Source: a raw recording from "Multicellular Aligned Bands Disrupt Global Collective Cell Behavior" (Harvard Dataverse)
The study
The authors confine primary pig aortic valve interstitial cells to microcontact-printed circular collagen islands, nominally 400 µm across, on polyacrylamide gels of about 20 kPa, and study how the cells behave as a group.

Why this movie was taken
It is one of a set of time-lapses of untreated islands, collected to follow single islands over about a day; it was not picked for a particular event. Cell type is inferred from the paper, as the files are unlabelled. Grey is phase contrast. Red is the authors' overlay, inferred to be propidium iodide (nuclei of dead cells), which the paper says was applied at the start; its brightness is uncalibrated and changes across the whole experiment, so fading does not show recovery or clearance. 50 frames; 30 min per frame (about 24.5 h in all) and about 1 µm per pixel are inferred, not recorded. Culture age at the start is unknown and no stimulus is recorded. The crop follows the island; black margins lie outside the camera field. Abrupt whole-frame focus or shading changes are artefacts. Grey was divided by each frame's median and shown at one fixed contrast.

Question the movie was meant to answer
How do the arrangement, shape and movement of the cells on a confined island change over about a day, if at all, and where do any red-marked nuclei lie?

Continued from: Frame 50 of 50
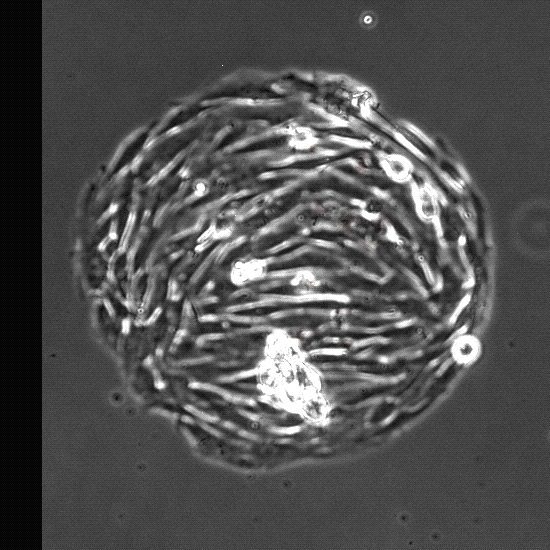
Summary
Valve interstitial cells confined to one adhesive disc form a coupled sheet: they hold matrix, pull on one another and align with neighbours. At 0 h, layered spindles wrap the rim around broader, mostly transverse core cells.

From 3–4 h, cells repeatedly round and re-spread. Several form touching pairs (for example frames 22, 30, 40 and 49), supporting mitosis, usually with re-spreading within about an hour. Cell length shows no clear change; width falls by at most about a tenth, which focus alone could explain. Arcs develop in the core by 6.5–7.5 h, become angular arches by 10 h and smooth from about 18 h. Straight cells persist below, and both groups converge near the lower-left and right rim.

The outermost cells meanwhile slide anticlockwise at about 7 µm/h while the core shows no net turning. The edge shifts and refills locally, especially at 15–18 h and 23–24.5 h. About six cells round together at 23.5 h, yet the order survives. A few granular bodies suggest later deaths, unconfirmed because the marker fades.

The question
Largely answered for arrangement and movement. A ring around a crossing core becomes a ring whose curvature extends through the upper core, above straight lower cells (frames 1, 21, 34, 42 and 50). Individual cells round, re-spread and bend. There is no rigid whole-island rotation, but the rim circulates, by roughly a sixth of a turn in the day.

Marked nuclei lie inside the rim, mostly at the upper-right core-ring boundary, with others in the upper, middle and lower core and at the right corner (frame 1). Only the right-corner nucleus lay clearly near an orientation defect. Faint signals later remain at inner sites (frames 34 and 42). Later deaths cannot be mapped. The island spans about 415 µm at the inferred scale, matching the nominal 400 µm.

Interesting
First, the two convergence points are +1/2 defects of a confined nematic. They start about 0.3 and 0.5 of the radius from the centre and sit near 0.75–0.85 from about frame 29, outlasting the cells that occupy them. Elastic theory for a passive nematic disc puts two such defects at 0.67 of the radius (PMC8767198), so these lie further out. The charge and outward shift are well supported in this island; the cause, whether activity, crowding or rim flow, is a guess. Discs of other sizes, with and without myosin inhibition, would test it.

Second, apparent daughters rejoin local alignment, even from a pair set across the arch limb (frames 40–42 and 49–50). Division might loosen the sheet while contact guidance restores order. Re-spreading is well supported; the mechanism is not. Nuclear and membrane labels could relate division axis to final alignment, with proliferation blocked in controls.

Third, the rim shears past a core band that spans the island and does not turn. Three other untreated islands drift the same way at their rim, at about 4 µm/h, so the handedness may be an inherent bias of these cells, though four islands cannot settle it. A scrap that landed at frame 33 rides the same way but faster than its neighbours. The core's straight, aligned cells may block global rotation; that link is a guess. Velocity mapping of labelled cells in more islands, with the core band cut or myosin inhibited, would test it.

